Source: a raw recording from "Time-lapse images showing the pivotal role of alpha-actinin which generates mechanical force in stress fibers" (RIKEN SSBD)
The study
The authors reduce the actin crosslinker alpha-actinin in mouse C2C12 myoblasts with an shRNA against all four isoforms (a knockdown, not a knockout) and compare them with cells expressing a non-targeting shRNA. The dataset holds confocal time-lapse of stress fibers, FRAP of GFP-actin, and migration movies.

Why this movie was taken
It is one of many 4-hour single-cell migration recordings, of knockdown or control cells on fibronectin-coated glass or 2.3 kPa polyacrylamide gel. This one shows knockdown cells seeded sparsely on glass and grown overnight. Grey is phase contrast (37 C, 5% CO2); there is no fluorescent marker, so alpha-actinin and stress fibers are not labelled. Single panel, 25 frames, 10 min apart, 0 to 240 min; 0.441 µm per pixel, field 353 x 265 µm. No stimulus or drug is recorded. Seven focal planes 2 µm apart were taken; only the sharpest overall is shown. Contrast is fixed, so bright halos can clip, and drift is not corrected. Stationary blurred rings are probably out-of-focus material or optics, and whole-field brightness changes are probably instrumental (both inferred).

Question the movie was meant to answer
How do sparse myoblasts with reduced alpha-actinin move and change shape on glass over four hours, for comparison with control cells and with soft gel?

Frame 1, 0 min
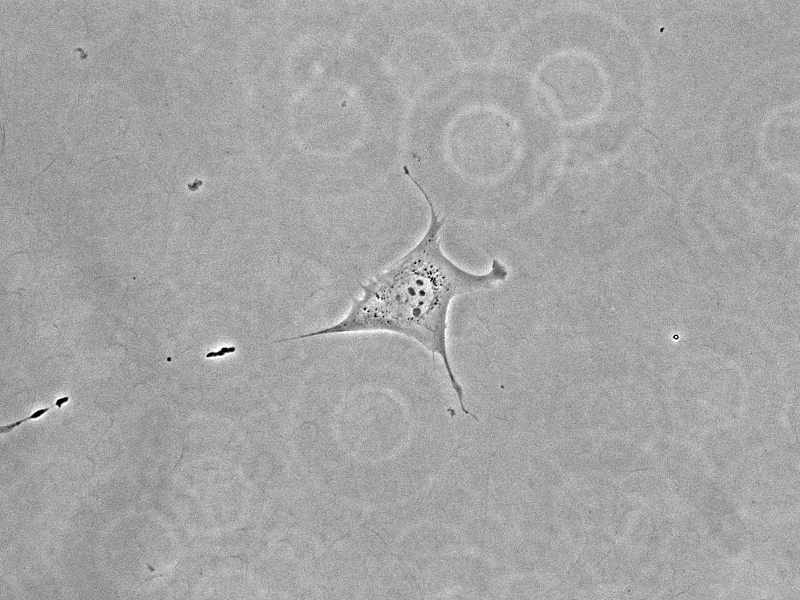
This myoblast is anchored at a few distant points and has not settled on a direction of travel. Four tapered arms reach from a central body, spanning roughly 110 µm from tip to tip, and the cell margin curves inward between them. In other adherent cells, such concave edges form where actomyosin tension pulls the cortex between integrin adhesions, so this cell is probably still contractile despite the knockdown.

Normally, a crawling cell pushes out a lamellipodium by actin polymerization, grips fibronectin through integrins, and uses myosin II to pull the body forward and release the rear. Alpha-actinin crosslinks actin filaments in stress fibers and helps couple them to adhesions. The movie asks how reducing it changes protrusion, traction and detachment on stiff glass, though neither fibers nor adhesions can be seen here.

Only one arm ends in a broad, fan-like tip, the best candidate for an active lamellipodium; the others are thin and could be retraction tails or anchored extensions. Small irregular bumps on the opposite flank may be ruffles or blebs. The nucleus, with several dense nucleoli, sits centrally among dark granules, probably lipid droplets or lysosomes, and the cell looks well spread and healthy. One frame cannot show which arms are growing, and control cells are needed to attribute this shape to the knockdown.

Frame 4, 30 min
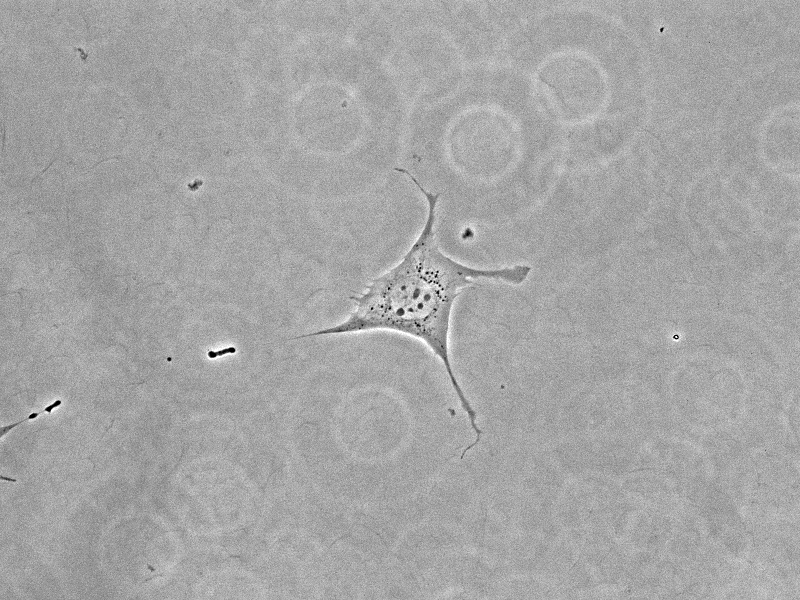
The myoblast is extending opposing arms without moving its body: the nucleus shifts only a few micrometres, so there is still no net direction. The fan-tipped arm lengthens by about 10 µm, its tip narrowing to a point and then widening again, which fits local bursts of actin polymerization and new adhesion rather than one steady lamellipodium.

The arm on the side opposite the upper process also protrudes, so my earlier suggestion that the thin arms were tails or anchors does not hold for it. A swelling already on its shaft at 0 min moves outward by about 10 µm in each 10 min and opens into a small fan at 20 min, perhaps a pulse of cytoplasm or actin delivered to the tip; by 30 min the fan has collapsed and a thin, hooked extension continues beyond it. The upper arm swells briefly along its shaft, while the long tapered arm draws back slightly, mostly after 20 min.

Competing pulls could be holding the body in place while the nucleus turns inside it. The nucleoli keep their mutual pattern and turn together clockwise by about 55–60°, half of it in the first 10 min, around a nearly stationary centre. That is true nuclear rotation, not a focus change. Whether reduced alpha-actinin destabilizes these tips needs the control movies.

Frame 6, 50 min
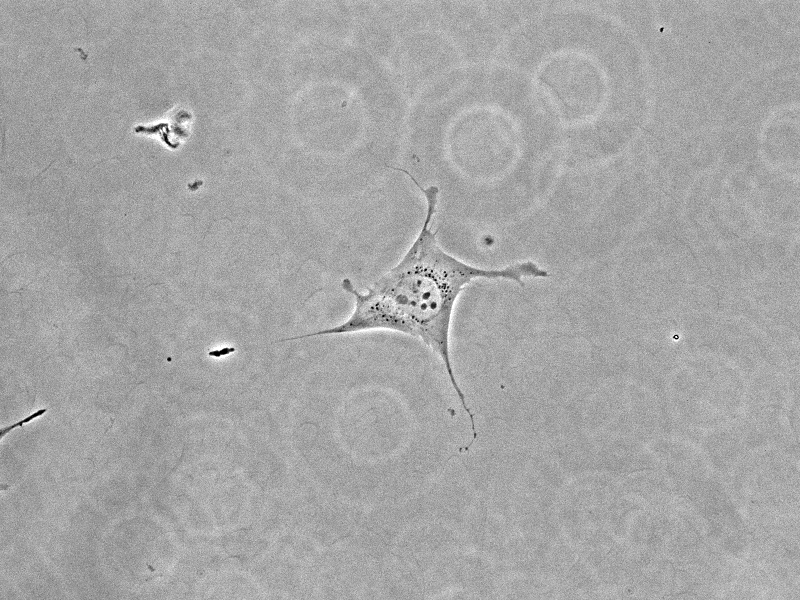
The myoblast is still redistributing protrusion among its arms instead of moving its body. The fan-tipped arm gains roughly 9 µm, mostly by 40 min, then spreads a ragged fan behind its pointed tip by 50 min, repeating the earlier extend-then-widen cycle. A small fan also opens at the bend of the upper arm and then narrows, and a flank spike grows into a short, club-ended process, so at least one of those early bumps was a nascent protrusion. The long tapered arm, previously retreating, re-extends several micrometres.

The lower arm loses its gain: its shaft thins and beads while the tip withdraws slightly. This suggests cytoplasm draining inward while residual adhesions hold the tip.

The nucleoli turn together clockwise, by about 35–40° over 20 min, while the nucleus shifts only about 2 µm. That supports nuclear rotation over a focus change. In other cells, dynein on microtubules or actin flow coupled to the nuclear envelope drives such turning; neither is visible here.

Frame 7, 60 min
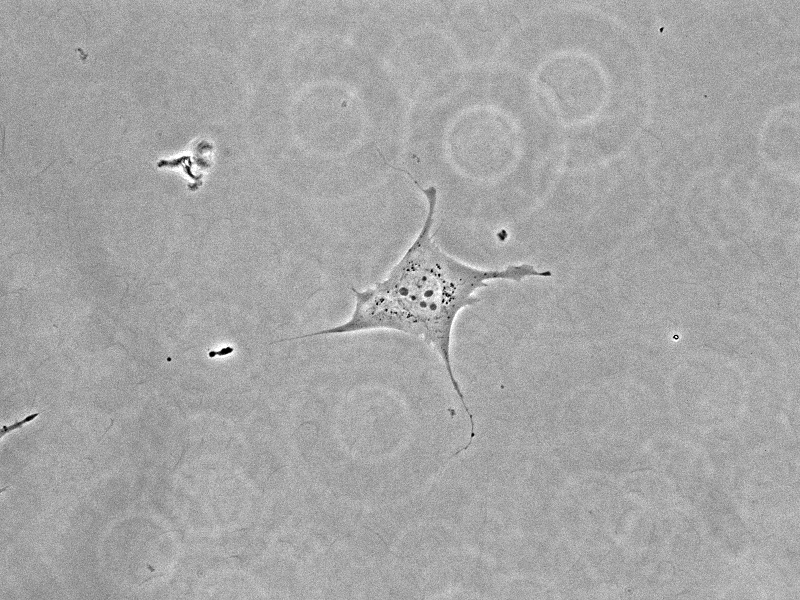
The myoblast is still testing several directions at once, and some of its newest protrusions prove short-lived. The flank process loses its club end and shrinks by a few micrometres to a pointed stub, so it probably never formed adhesions strong enough to last. The fan-tipped arm's ragged fan narrows again while its tip gains only 1–2 µm, and small jagged protrusions appear at that arm's base, suggesting that actin assembly has shifted closer to the body.

The thin thread beyond the upper bend reaches about 10 µm farther. Because the bend itself stays put, this is not a retraction fibre paid out by a retreating arm; it is more likely filopodium-like growth, although part of the thread may just have come into focus. The lower arm remains thin, keeping one prominent bead and a fine end.

The nucleoli turn roughly another 10–15° clockwise while their centre shifts less than 2 µm, so nuclear rotation continues without travel.

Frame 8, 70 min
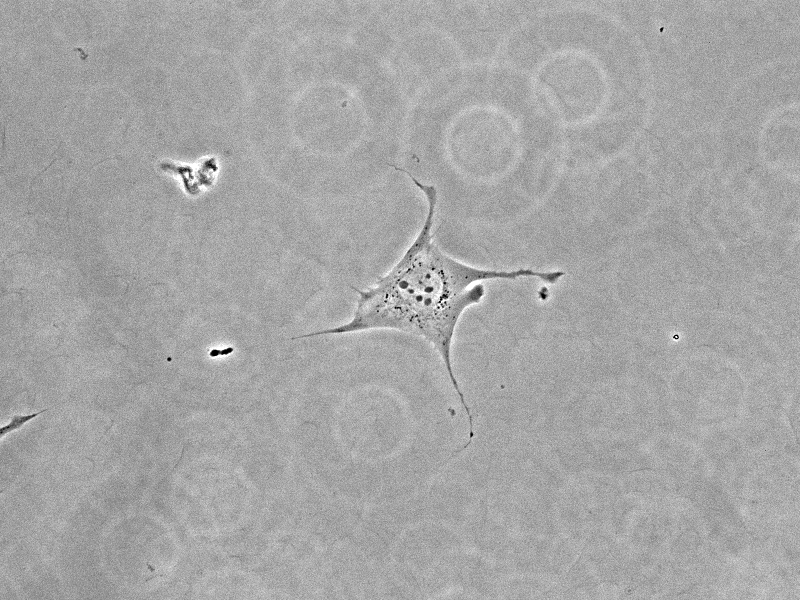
The myoblast now retracts one arm while adding protrusion on the opposite side, the first hint of a bias but not yet travel. The long tapered arm shortens by about 9 µm, losing its earlier re-extension, while the fan-tipped arm gains 5–6 µm, its shaft thinning behind a small new terminal fan. This probably combines release of weak adhesions with renewed actin assembly at the far tip.

At the fan-tipped arm's base, a lobe roughly 10–12 µm long replaces the jagged protrusions. Its dense interior and strong halo suggest a thick, raised structure, perhaps a ruffle folding upward or a bleb, rather than a flat lamellipodium.

The upper thread shortens by about 8 µm and changes course, but its base thickens, so the arm may be filling an exploratory extension that stayed attached. The lower arm barely changes. The nucleus turns another 10–12° clockwise and shifts about 2.5 µm toward the upper arm, not along the apparent bias.

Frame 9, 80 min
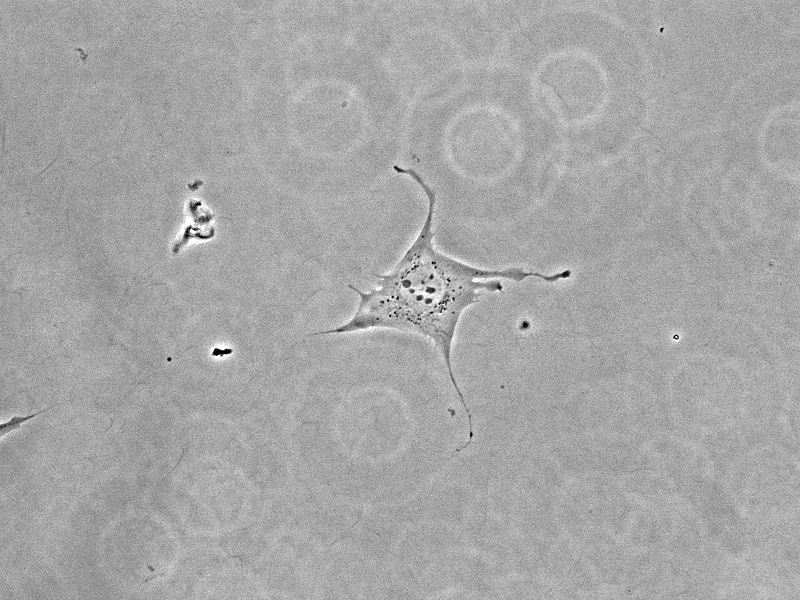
The myoblast keeps withdrawing its long tapered arm while consolidating protrusions elsewhere, yet the body has not followed. That arm loses another 5–6 µm, about 14 µm over 20 min, and its base thickens, as expected if adhesions release in steps and contraction draws cytoplasm inward.

The thin upper thread has become a proper arm tip: the former bend is smoothed into a continuous, thicker process with a dense knob almost where the thread ended. This strengthens the idea that an attached exploratory extension is being filled with cytoplasm.

The lobe beside the fan-tipped arm is now a narrower, dense-tipped process reaching about 8 µm farther, which makes my earlier bleb alternative less likely. The fan-tipped arm gains only 2–3 µm, its fan collapsing to a club, and a new spike appears on the opposite flank. The bias therefore remains weak.

Nuclear rotation slows to roughly 4–8° clockwise, with under 1 µm of displacement.

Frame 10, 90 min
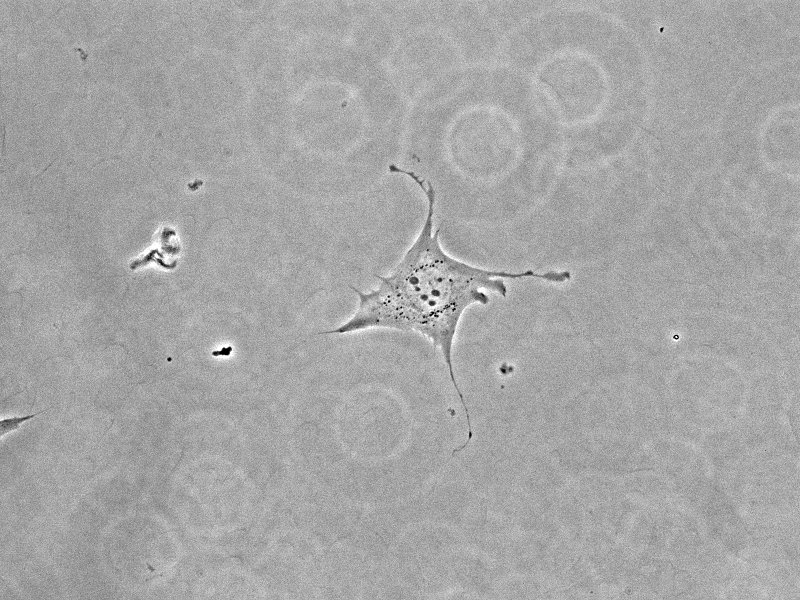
The myoblast's bias toward the fan-tipped arm strengthens slightly: the nucleus shifts about 2.5 µm that way and now lies roughly 7 µm from its starting point, a slow creep rather than travel. The long tapered arm still withdraws opposite, by about 3 µm in its thicker part and about 6 µm at its faint tip. Its retraction has therefore not clearly slowed, so adhesions at that end are probably still letting go.

The fan-tipped arm gains no length, although its club broadens. Protrusion is instead more evident near its base, where the dense-tipped process widens and a second dense lobe appears beside it. Actin assembly there is probably building several thick, perhaps ruffling protrusions rather than one broad lamellipodium.

The filling of the upper arm that I described at 80 min was not lasting: its outer part thins, becomes jagged, and leaves a spur at the old bend. Because the knobbed tip still advances about 2 µm, cytoplasm probably drained back while the tip stayed attached.

The nucleus also turns another 12–13° clockwise, so the slowdown was temporary.

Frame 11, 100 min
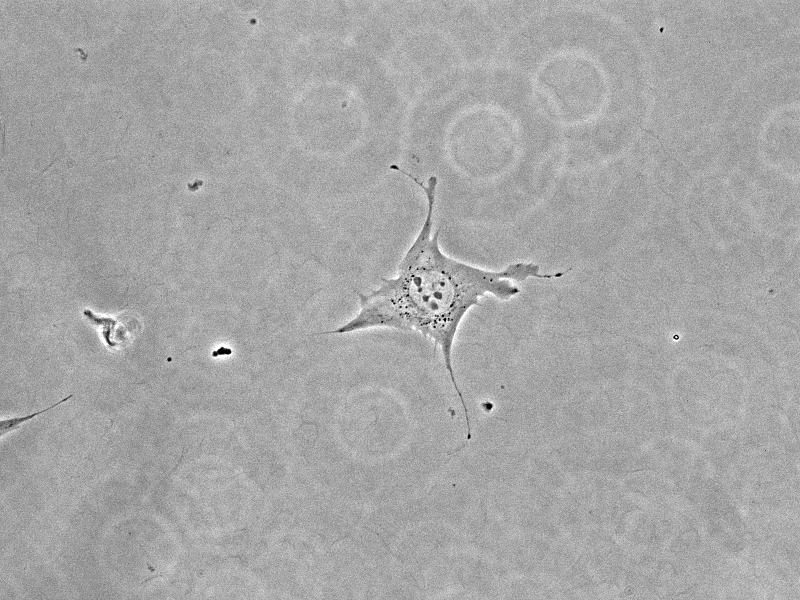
The myoblast is turning its scattered protrusions beside the fan-tipped arm into a broader front. The two dense lobes there have become one flatter process reaching about 5 µm farther, and a ragged fan opens midway along the arm itself, so actin assembly is probably spreading the membrane against the fibronectin. The arm's outer club thins to a beaded thread with its tip held nearly in place; cytoplasm probably drained back while the tip stayed attached.

The opposite side is quieter: the long tapered arm stops shortening, and its flank spikes shrink to stubs. The bias now comes from protrusion rather than rear release, and that still-anchored arm could be restraining the body. The upper arm's outer part drains further, leaving its knob on a thread while the old spur rounds up into a blunt end.

The nucleus shifts only 1–2 µm, obliquely between the front and the lower arm, and turns about 5° clockwise. Separately, a neighbouring cell at the field edge extends its pointed process by about 10 µm.

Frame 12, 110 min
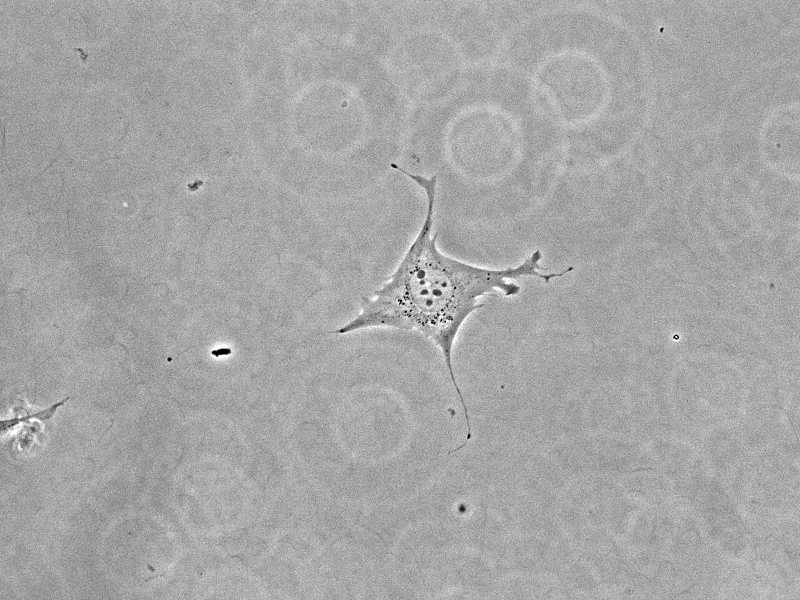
The myoblast does not keep the front it seemed to be building at 100 min: that broader protrusion was transient. The midway fan on the fan-tipped arm splits into two narrow branches, one new and dense-tipped, the other on the old thread and only 1–2 µm longer. The flattened process beside it shrinks back to a ragged stub. Actin assembly probably persisted at a few attached points while the membrane between them withdrew.

Spreading appears elsewhere instead. The outer upper arm refills into a triangular web while its knob stays put, supporting repeated filling and draining around a lasting attachment. On the flank above the long tapered arm, a thin veil with gaps replaces the spikes. That arm's tip becomes blunter as its trailing thread shortens, probably by retraction.

The nucleus shifts only about 1 µm and probably turns another 10–20° clockwise. The neighbour's process widens while its tip withdraws about 2 µm; the refractile cluster beside it is probably drifting debris, not blebbing.

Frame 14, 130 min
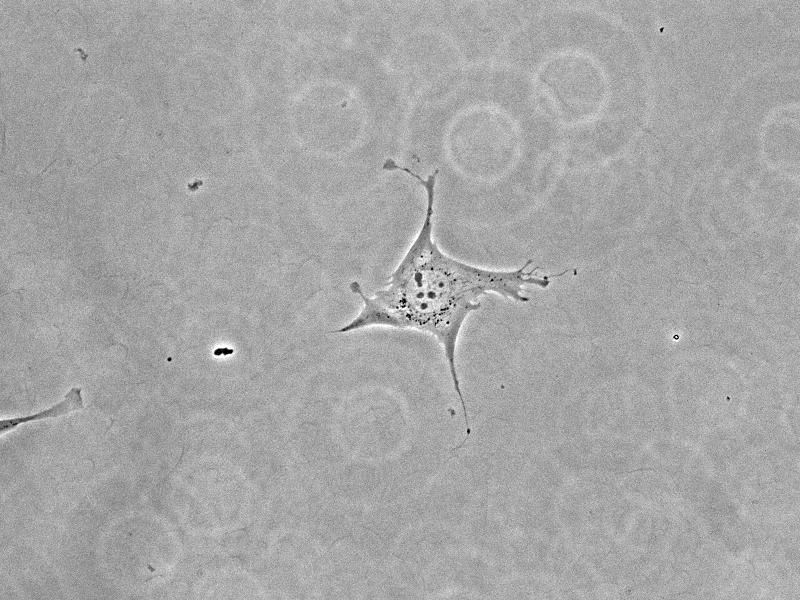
The myoblast is still building and dismantling protrusions instead of moving its body. The fan-tipped arm changes most. One of its dense-tipped side branches opens into a rounded fan by 120 min, then by 130 min the outer arm is a broader, several-fingered end whose longest finger reaches roughly 13 µm beyond that branch's earlier tip. The fan itself is gone, so actin assembly probably persisted at attached points. The old thread stays thin while its bead holds position, consistent with a lasting attachment.

The upper arm's web drains by 130 min as its terminal knob swells into a small club. The perforated veil gives way to a club-ended process beside the long tapered arm, whose tip stays put. The lower arm retracts about 2 µm.

The nucleus shifts roughly 2 µm away from the fingered front and turns about 10° clockwise, then about as much back, so its steady rotation has stalled. Inside it, a small nucleolus touches the largest one by 120 min and is joined to it by a neck at 130 min. They are probably coalescing, though overlap in depth is possible; in human cells nucleoli fuse like slow liquid droplets and take hours to round up [PMC6879204].

The neighbour's pointed process spreads into a lamellipodium-like fan, then advances about 4 µm by 130 min. The adjacent refractile cluster has vanished, supporting drifting debris.

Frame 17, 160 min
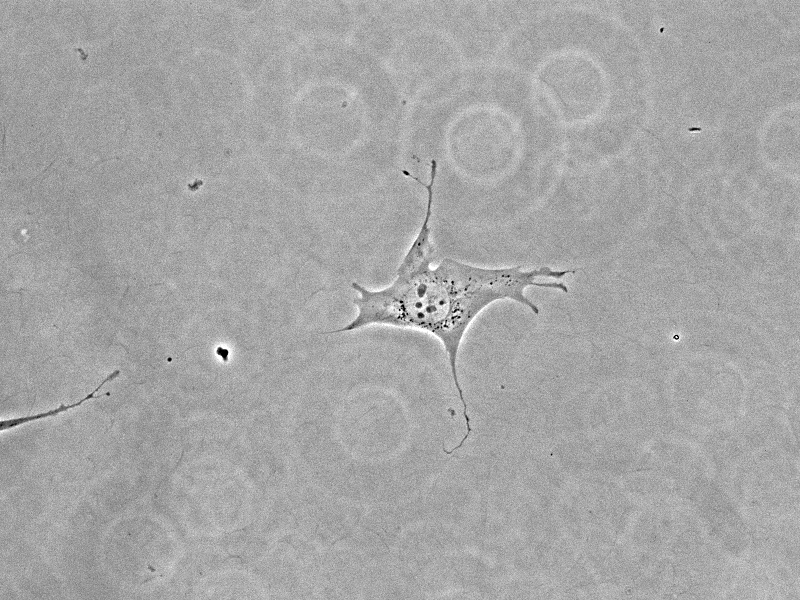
The myoblast's nucleus shifts about 5 µm toward the lower arm, mostly after 140 min, its largest displacement in one interval so far, yet the arms still spread in opposing directions. Because the nucleus moves across the fingered front's axis, this is probably a change in tension between arms rather than migration.

At that front, two fingers lengthen by roughly 8 µm, while the old thread thickens into a third without its tip advancing, supporting refilling along an attached extension. Membrane also fills between the long tapered arm and its club-ended neighbour, making a broader edge. On the lower arm a small swelling moves outward about 17 µm in 30 min and the fine end beyond the bend becomes more distinct, so material is probably being passed to that tip.

The upper arm's knob withdraws about 8 µm, so its attachment was less lasting than I suggested; the sibling spur gains about 4 µm. A bright cleft at that arm's base by 160 min may mark the body pulling away.

The nucleoli turn counterclockwise by about 15°, then clockwise by about 30° in the last 10 min, so rotation can reverse. The necked pair has shortened into one rounder body, as expected of coalescence. The neighbour's process advances nearly 20 µm as its fan collapses into a beaded fork.

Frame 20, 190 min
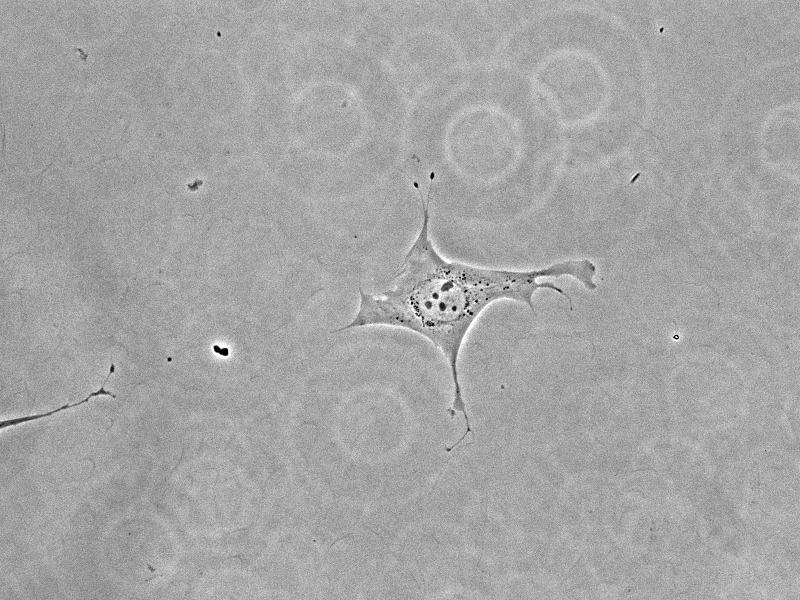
The myoblast's nucleus now moves about 6 µm toward the fingered front, its largest step yet along the protrusive axis. The outermost finger advances 8–9 µm, mostly by 170 min, then spreads into a fan that persists at 190 min. The neighbouring fingers drain to thin spikes, so actin assembly is probably concentrating in one dominant protrusion. The fan may be gripping well enough for contraction to pull the body, but the anchored tapered arm opposite still prevents calling this sustained migration.

The upper arm retracts: its fork slides inward and its tips withdraw about 6 µm, leaving dense knobs on threads. The bright cleft at its base closes into a smooth concave edge, so it was not a lasting separation. The lower arm's shaft refills behind a larger swelling than the last, which appears near its base at 170 min and lies about 20 µm farther out by 190 min. It is perhaps one travelling pulse of cytoplasm or actin, and the arm's tip stays fixed meanwhile.

The nucleus turns roughly 35–45° clockwise. The neighbour's fork merges into a fan and re-forms without net advance.

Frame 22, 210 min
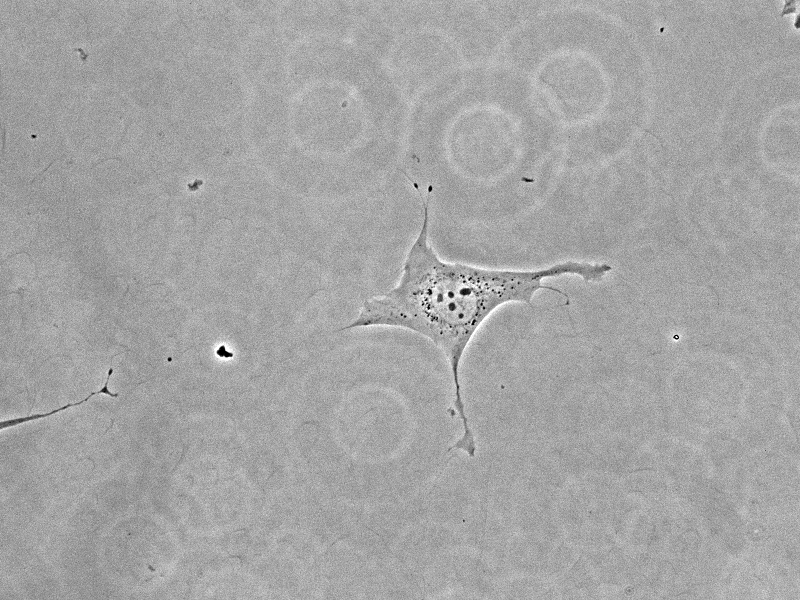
The myoblast's body follows its dominant protrusion for a second interval: the nucleus shifts about 5 µm more toward the fingered front, or roughly 12 µm over 50 min. This begins to look like travel. The front tip gains 6–7 µm. The long tapered arm opposite loses its upper corner and becomes thinner and fainter, but its fine tip withdraws no more than 1–2 µm, so contraction is probably drawing cytoplasm out of a rear that still holds. The fan I called persistent widened at 200 min but narrowed to a dark-tipped point by 210 min, so protrusion remains intermittent.

The lower arm's swelling moves outward, fills the former bend by 200 min and opens into a small fan about 11 µm past it. This supports a travelling pulse of cytoplasm or actin, which apparently renewed protrusion at that tip, across the body's path. One upper knob retracts about 5 µm while its sibling stays attached.

The nucleus turns another 30° clockwise; the neighbour's fork barely changes.

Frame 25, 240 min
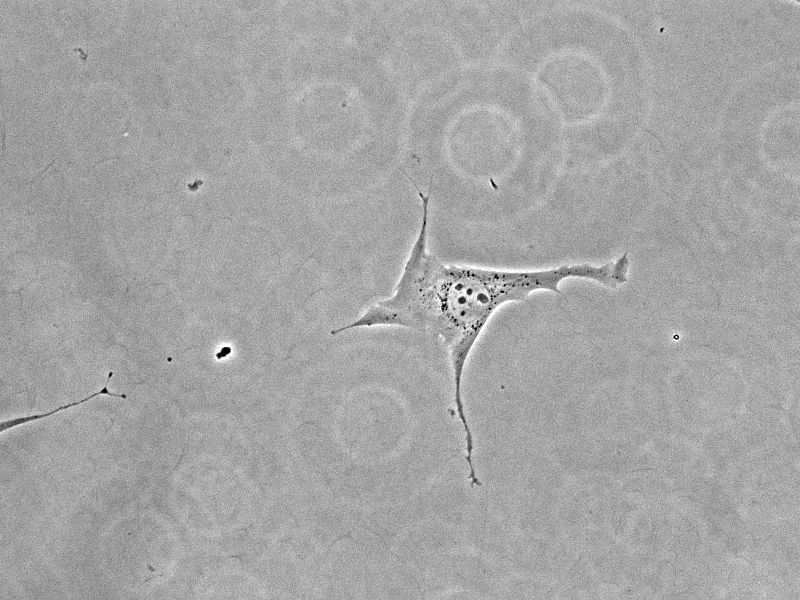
The myoblast is now travelling along its dominant protrusion: its nucleus moves about 6 µm more toward the fingered front, mostly after 220 min, or roughly 18 µm in 80 min. Dark granules spread into the front arm, so cytoplasm and organelles follow. The tip curls into a hook, then reopens as a fan, gaining 7–8 µm. The side finger beneath shortens as scalloped edges form, probably cortex pulled taut between remaining adhesions.

The upper arm's knobs slide inward, leaving thin threads ahead of them, probably retraction fibres still stuck to the fibronectin. The tapered arm opposite the front narrows, but its outer thread thickens and gains a dense knob while the tip moves outward only 1–2 µm, so cytoplasm probably refilled an end that never let go. The lower arm's fan spreads, advances about 12 µm, then drains to a beaded, forked end.

The nucleus turns about 40° clockwise, mostly after 230 min. The cell thus ends polarized but unreleased at the rear; whether alpha-actinin loss slows detachment requires the controls.

